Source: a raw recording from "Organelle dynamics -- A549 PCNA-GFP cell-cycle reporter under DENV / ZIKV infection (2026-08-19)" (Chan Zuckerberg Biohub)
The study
Live A549 human lung adenocarcinoma cells, endogenously tagged with PCNA-GFP, were left uninfected or infected with dengue or Zika virus at MOI 5 (70,000 cells seeded per well) and imaged in 3D on a correlative label-free and light-sheet microscope. There are 25 fields per condition, one well each; fields of one well can overlap, so they are not independent replicates.

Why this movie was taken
It is one field of the dengue well (B3), in a collection made to follow organelle and cell-cycle markers during infection; it was not chosen for what it shows. Left: PCNA-GFP (white), a reporter of DNA replication foci in S phase. Right: label-free phase of the same field, one plane. No channel reports which cells are infected. 67 frames, 30 min apart, from 5 to 38 h after infection; virus was added before filming. 0.227 µm per pixel. The fluorescence is a projection that may not span the cells' whole depth, shown with gamma 0.55 and fixed contrast; the brightest parts can saturate. Bleaching, drift and focus are uncorrected.

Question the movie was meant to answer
Do the PCNA signal, its pattern and location, and the cells' division, shape and survival change over this period in a dengue-exposed culture, and if so, when and in which cells?

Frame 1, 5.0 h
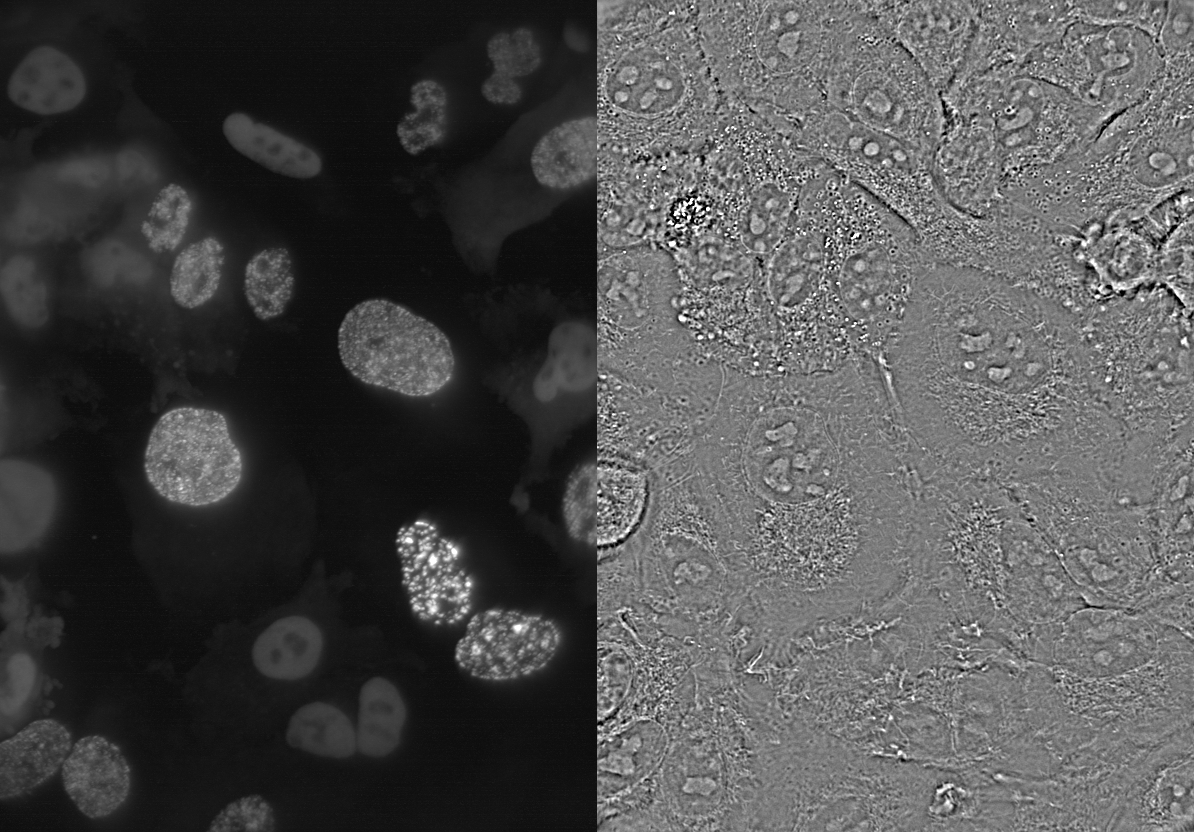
These A549 lung carcinoma cells are still cycling asynchronously five hours into dengue exposure, and many are copying their DNA. PCNA is the ring-shaped clamp that holds polymerases on DNA. In G1 and G2 it is spread through the nucleoplasm, and in S phase it gathers at replication sites, from many fine foci early to fewer, coarser ones late. Here several nuclei, including two very large ones, carry dense fine foci that suggest earlier S phase, while a neighbouring pair has bright, coarse clusters typical of mid-to-late S. Other nuclei are smooth with dark nucleoli, so they are outside S, though one frame cannot separate G1 from G2. The large nuclei probably reflect extra genome copies, which would predate any viral effect.

Phase shows mostly flat, spread cells with clear nucleoli and granular cytoplasm beside some nuclei, probably organelle-rich. One group is packed with refractile granules, yet its nuclei still hold replication foci. A few cells are rounded or retracted, which could mean mitosis or stress.

Dengue is an RNA virus that replicates on ER membranes, so any effect on PCNA would be indirect. Nothing here identifies infected cells; this frame is a baseline for following S-phase progress, division and survival.

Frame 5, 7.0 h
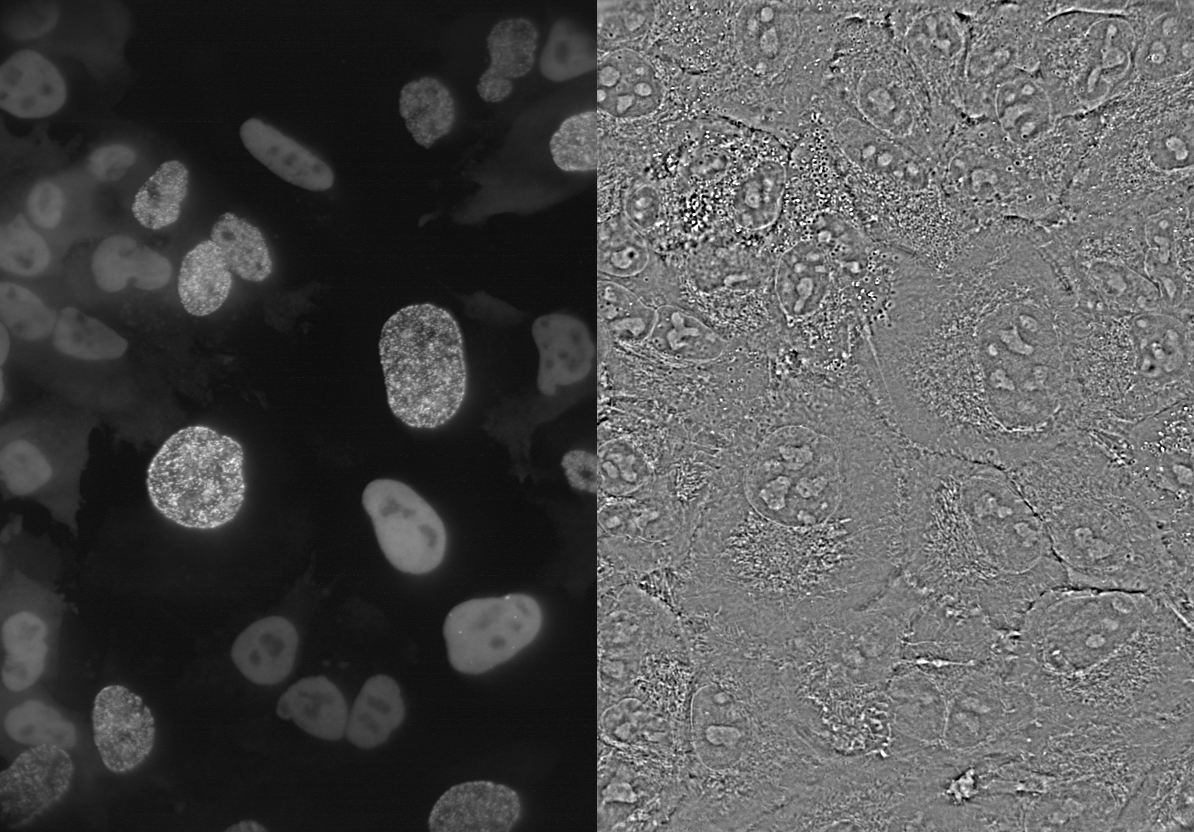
The neighbouring pair with coarse PCNA clusters finishes copying its DNA and enters G2. One nucleus loses its foci between 5.5 and 6.0 h; the other still has them at 6.0 h, keeps only scattered spots at 6.5 h and is almost smooth by 7.0 h. As the last replication forks finish, the clamps are unloaded, so PCNA spreads through the nucleoplasm and leaves the nucleoli dark. This places the pair in late S at the start. Both stay brighter than the other smooth nuclei, as expected if PCNA built up during S; the dimmer ones are probably in G1 or resting.

The two very large nuclei keep replicating, and their foci sharpen, most clearly in the rounder one, suggesting progress within S. The nuclei in the granule-filled group also keep their foci.

A rounded cell at the left edge, PCNA throughout it at 5.0 h, flattens by 6.0 h and shows a PCNA-filled nucleus by 7.0 h, so it was probably leaving mitosis and refilling its nucleus within about two hours. The retracted cell at the upper right has flattened or left. So these cells can complete S phase at 7 h, though their infection status is unknown.

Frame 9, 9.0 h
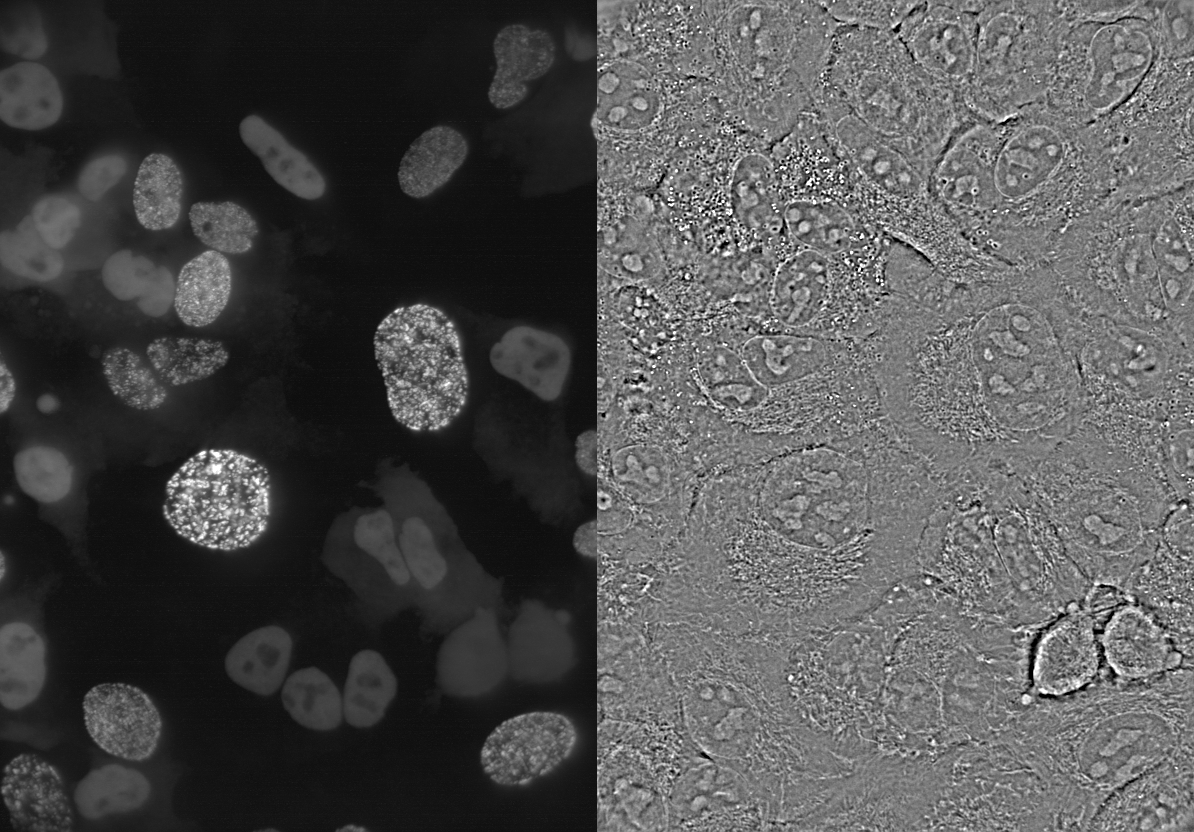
The G2 pair now enters mitosis in turn, and both cells divide. In the first, the nucleoli fade at 7.5 h and the cell is round by 8.0 h, with PCNA spread throughout it because the nuclear envelope has broken down. By 8.5 h two blebbing daughters are regaining nuclear PCNA, and by 9.0 h they have flattened, though much PCNA is still cytoplasmic. The second cell rounds up by 8.5 h, with a faint dark band that is probably its metaphase plate excluding PCNA, and by 9.0 h is two rounded daughters with no clear nuclear PCNA yet. This confirms G2, which lasted roughly 1–2 h.

Two adjacent, previously smooth nuclei gain replication foci, one by 8.5 h and the other by 9.0 h, so they were in G1 and have started S phase. Their close timing suggests sisters or one binucleate cell. In the very large nuclei the foci become brighter and coarser, the rounder one leading, as expected in mid-to-late S. S entry, S progression and division therefore all continue here, whatever these cells' infection status.

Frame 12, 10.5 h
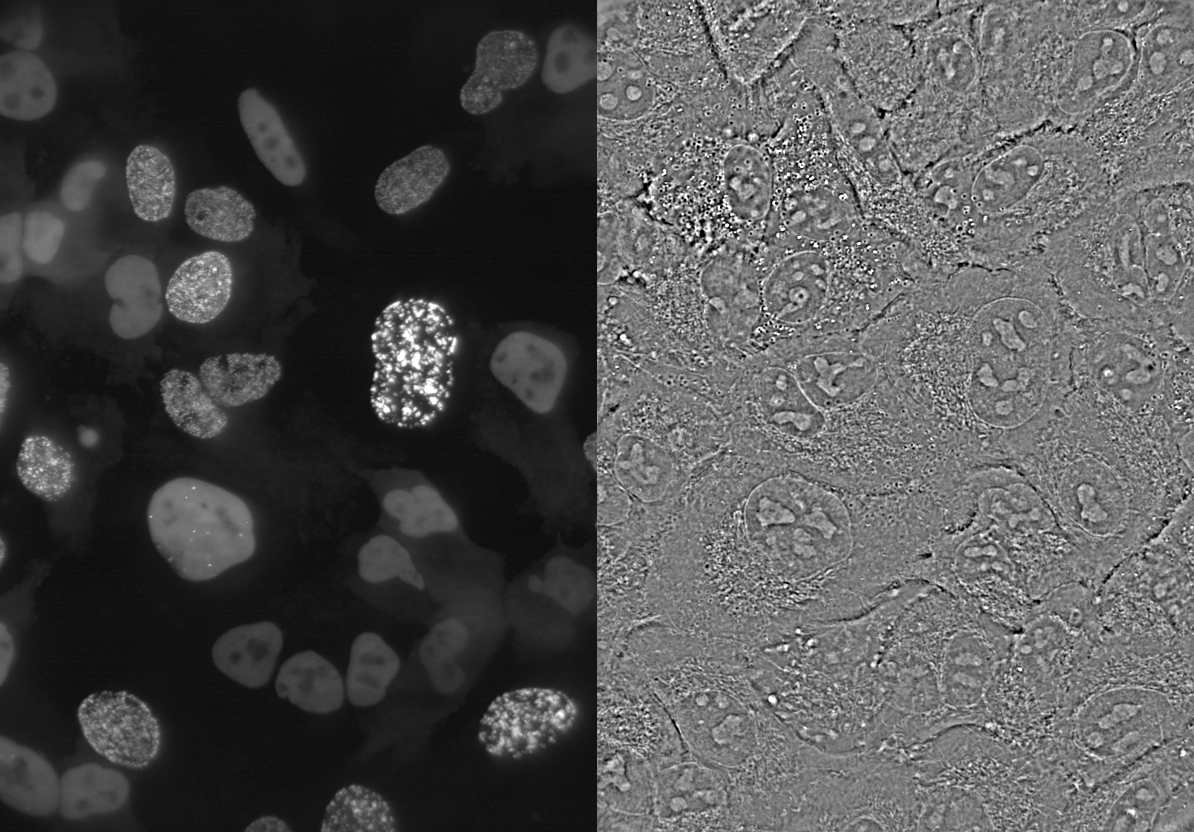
The rounder of the two very large nuclei finishes copying its DNA and probably enters G2. Its PCNA foci fuse into coarse clumps by 9.5 h, break up into scattered spots in a diffuse background by 10.0 h, and are nearly gone at 10.5 h as the last forks release their clamps. The other giant follows, with foci still coarsening. A nucleus near the lower edge of the left side clears its foci over the same hour.

Elsewhere a smooth nucleus near the left edge starts S phase: faint spots appear at 10.0 h and it is full of foci by 10.5 h. The second mitosis completes too, its daughters flattening by 9.5 h and rebuilding dim, PCNA-positive nuclei.

Several nuclei obvious in phase give almost no PCNA signal, perhaps because those cells are resting or poorly tagged, so PCNA cannot stage them. They are not all resting: one near the top loses its nucleoli at 9.5 h, rounds into an oval with condensed material at its centre at 10.0 h and reflattens by 10.5 h, probably another division. I see no arrest or death in the cells I can follow.

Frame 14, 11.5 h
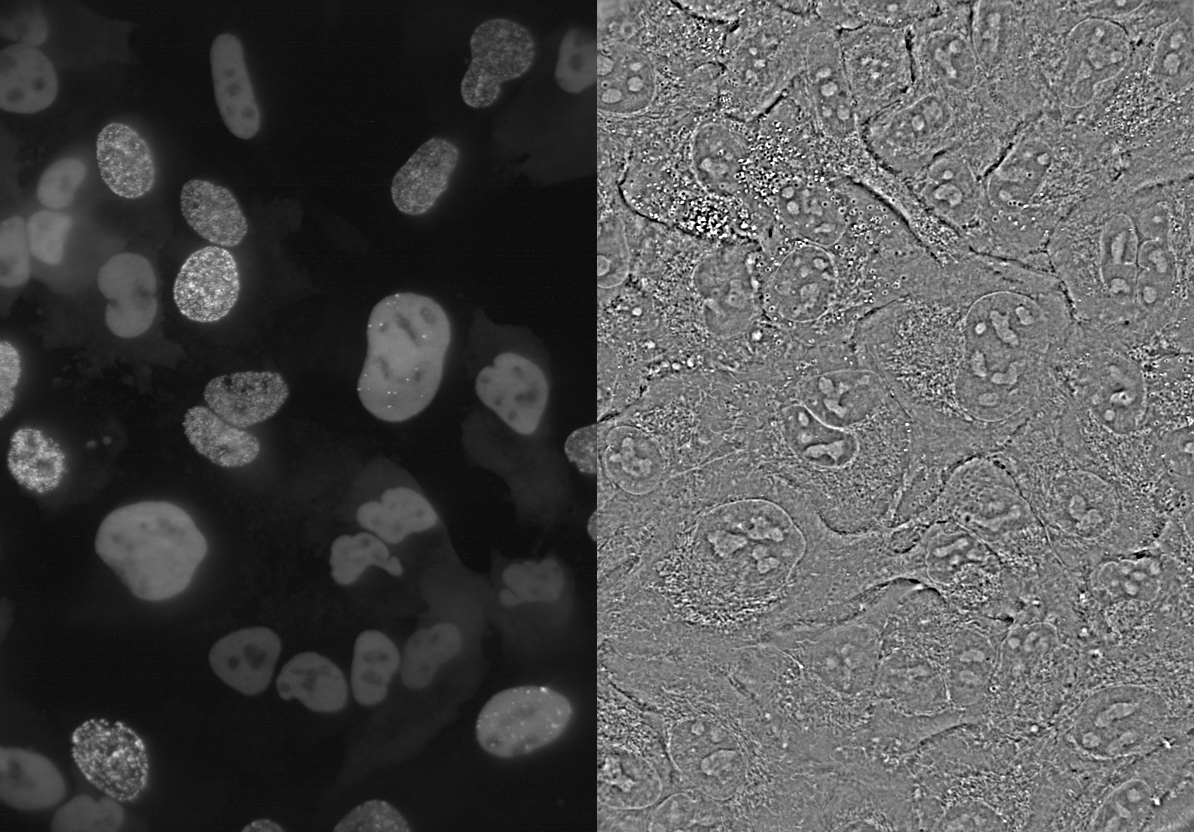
The second giant nucleus, the bilobed one, now finishes copying its DNA and probably enters G2, about an hour behind the rounder one. Its coarse PCNA clumps thin to separate clusters by 11.0 h while the nucleoplasm between them brightens, and only pinpoints remain at 11.5 h. Clamps released from the last forks probably feed that soluble pool, which leaves the nucleoli dark. A smaller nucleus near the lower right does the same, faster: it still has bright clusters at 11.0 h and only a few spots at 11.5 h. The rounder giant loses its last spots. This late-pattern sequence fits completed replication better than stalled forks. Both giants keep intact nuclear outlines and nucleoli, so neither is in mitosis yet.

The lower-left nucleus coarsens its foci, moving toward mid-S. The recent S-phase entrants and the granule-filled group keep replicating; the group's granules redistribute without visible loss of its cells. I see no division or death, and no sign of a block in S phase.

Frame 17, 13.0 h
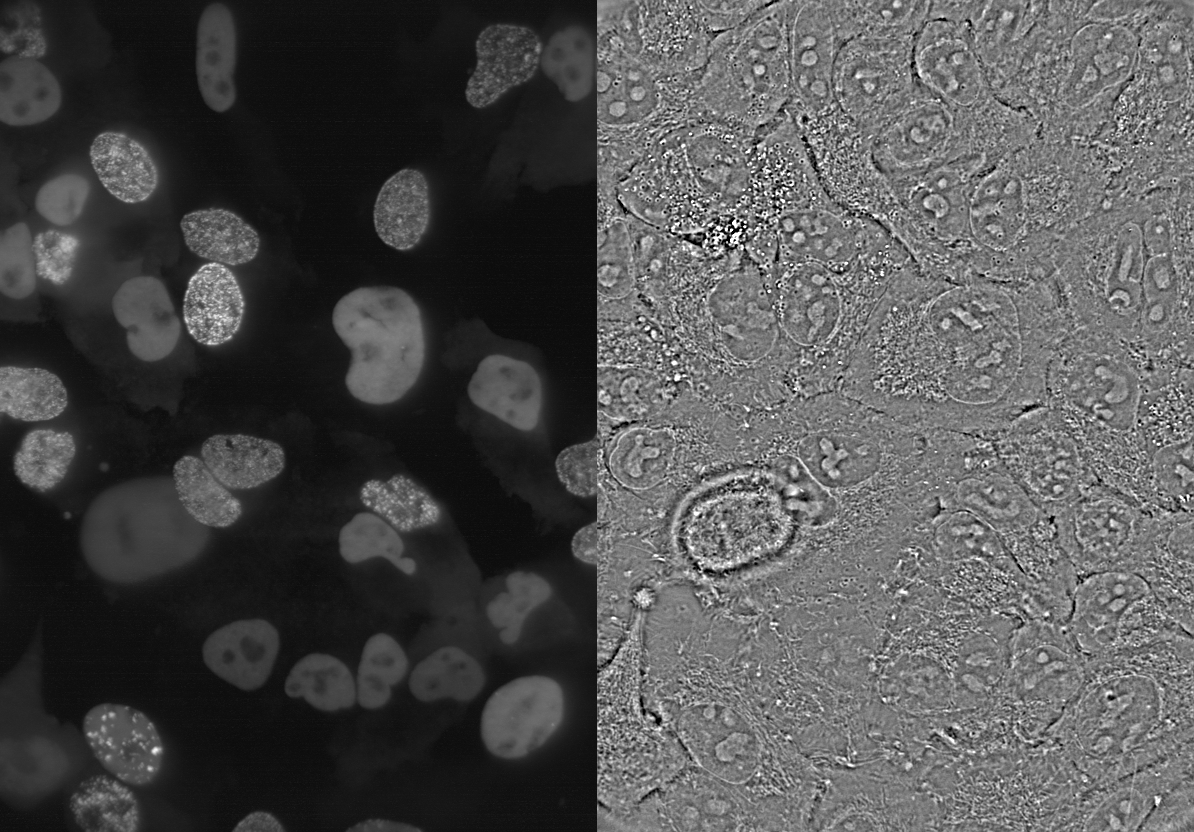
The rounder giant enters mitosis, confirming that it was in G2. Its nucleus is still intact at 12.0 h, though its nucleoli have paled. By 12.5 h the cell has rounded up on retraction fibres and PCNA fills it evenly and dimly, as expected once the nuclear envelope breaks down and the protein dilutes into the cytoplasm. A faint dark band suggests condensed chromosomes excluding PCNA. Its last foci went between 10.5 and 11.5 h, so G2 lasted about 1–2 h. At 13.0 h it is still undivided. The bilobed giant loses its last spots but keeps its nucleoli, so it stays in G2. A cell with almost no PCNA signal rounds up in phase at 12.0 h and is flat again by 12.5 h, probably another division.

Three smooth nuclei start S phase: one in the left-hand cluster by 12.0 h, a lobed one by 12.5 h while its partner stays smooth, and one at the lower-left edge by 13.0 h. The lobed pair are daughters of the first division at 8.5 h. The neighbouring lower-left nucleus falls to a few large spots, typical of late S. Beside it, one cell's PCNA turns dim and diffuse as its edge retracts, possibly early mitosis. Cycling continues, with no clear death.

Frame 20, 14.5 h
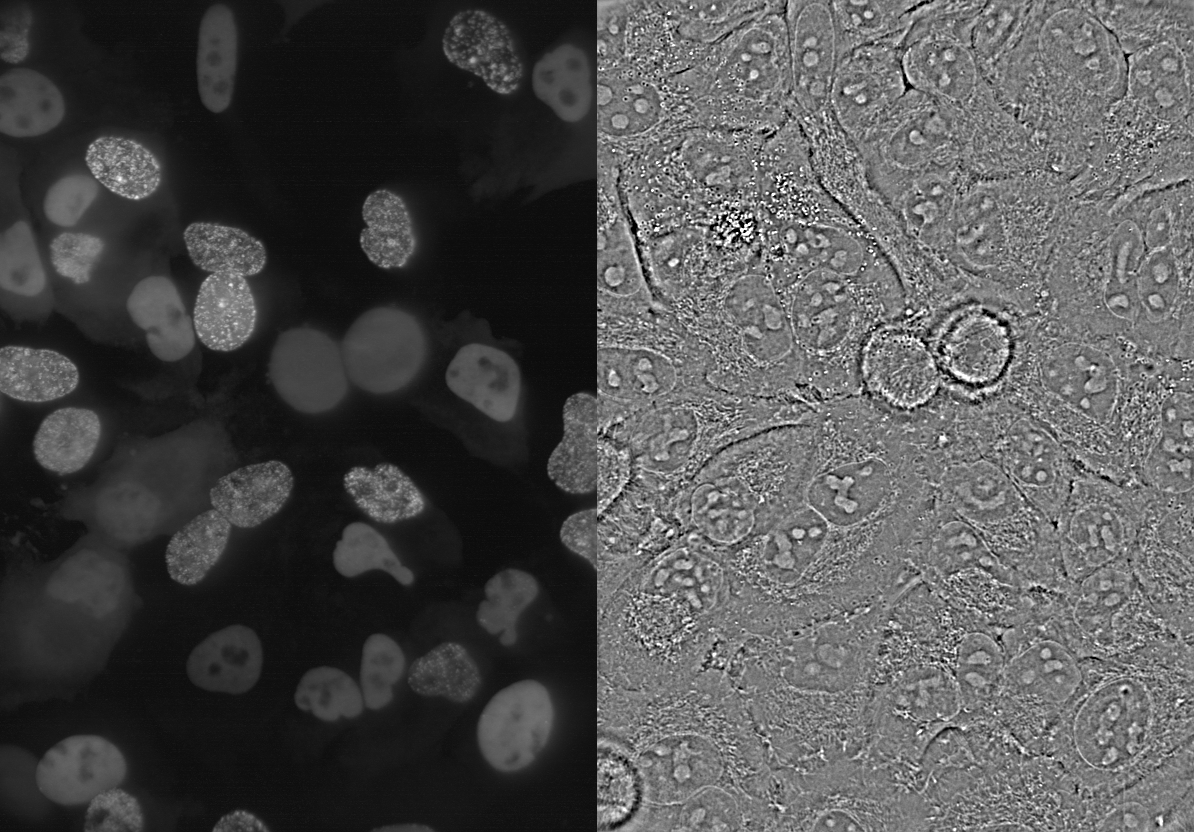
Both giant cells divide in two, so their size and probable extra genome copies do not stop them building a bipolar spindle. The rounder one has split by 13.5 h. Its daughters flatten by 14.0 h, and by 14.5 h their nuclei have visible nucleoli, although PCNA is still only modestly concentrated in them, as expected while nuclear import refills them. The bilobed giant's nucleoli fade at 13.5 h. By 14.0 h the cell is round, with a single dark band that is probably its metaphase plate excluding PCNA, and by 14.5 h it is two rounded daughters. It lost its last spots by 13.0 h, so its G2 was also short.

The lower-left nucleus loses its large spots and enters G2. Its retracting neighbour rounds up by 13.5 h, supporting mitosis, but stays round at 14.5 h without visible division. In the overlapping S-phase pair, the brighter nucleus is packed with coarse foci at 14.0 h and has mostly diffuse PCNA with scattered spots at 14.5 h. That is abrupt, and could be the end of S or an interruption of replication; its partner keeps its foci. The left-edge nucleus that entered S at 10.5 h also fades, with no coarse stage. A smooth nucleus in the lower row gains foci by 14.5 h. I see no clear death.

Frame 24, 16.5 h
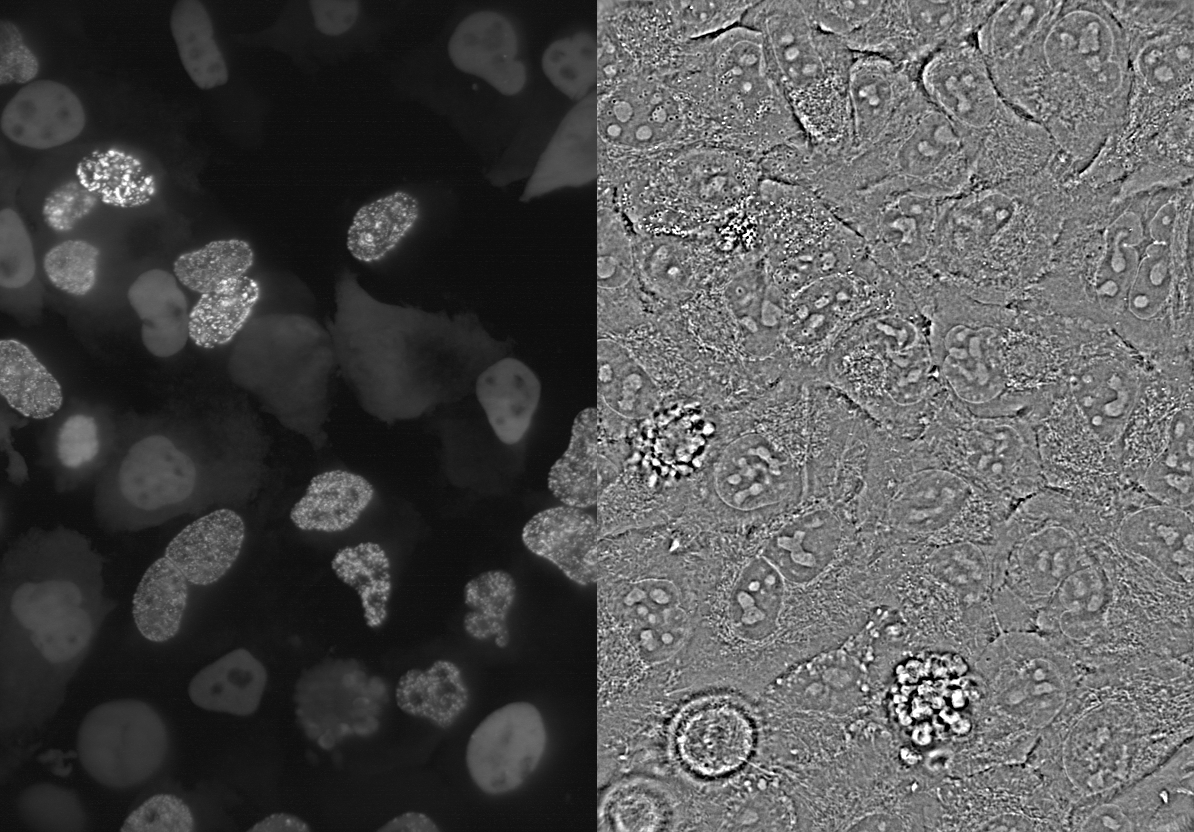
The first clear deaths occur here, in two places. Two adjacent smooth, non-replicating nuclei look intact at 15.5 h, but by 16.0 h they are distorted within a mass of blebs, and by 16.5 h their PCNA is dim and dispersed. They may share one binucleate cell. At the left, the nucleus that entered S at 10.5 h has already faded to nearly smooth by 15.5 h, with no coarse stage, and becomes a small, bright remnant inside a blebbing cell by 16.5 h. Its foci were lost before it collapsed, so replication may have stopped early. Such fast blebbing and shrinkage suggest apoptosis, but dengue, imaging stress or background death could each be responsible.

In the overlapping pair, the nucleus that dispersed its PCNA at 14.5 h regains spots at 16.0 h and is full of foci again at 16.5 h, while its partner stays unchanged. It had therefore not finished S; a pause and restart of replication fits better.

The survivors keep cycling. Two lobed nuclei start S phase by 15.0 and 15.5 h, while the late-S nucleus near the upper edge clears its foci by 16.0 h. The lower-left G2 cell disperses its PCNA by 16.0 h and rounds into mitosis by 16.5 h. The bilobed giant's daughters flatten with nucleoli visible, yet PCNA is barely concentrated in their nuclei. The cell rounded since 13.5 h remains undivided, suggesting mitotic delay or failing health.

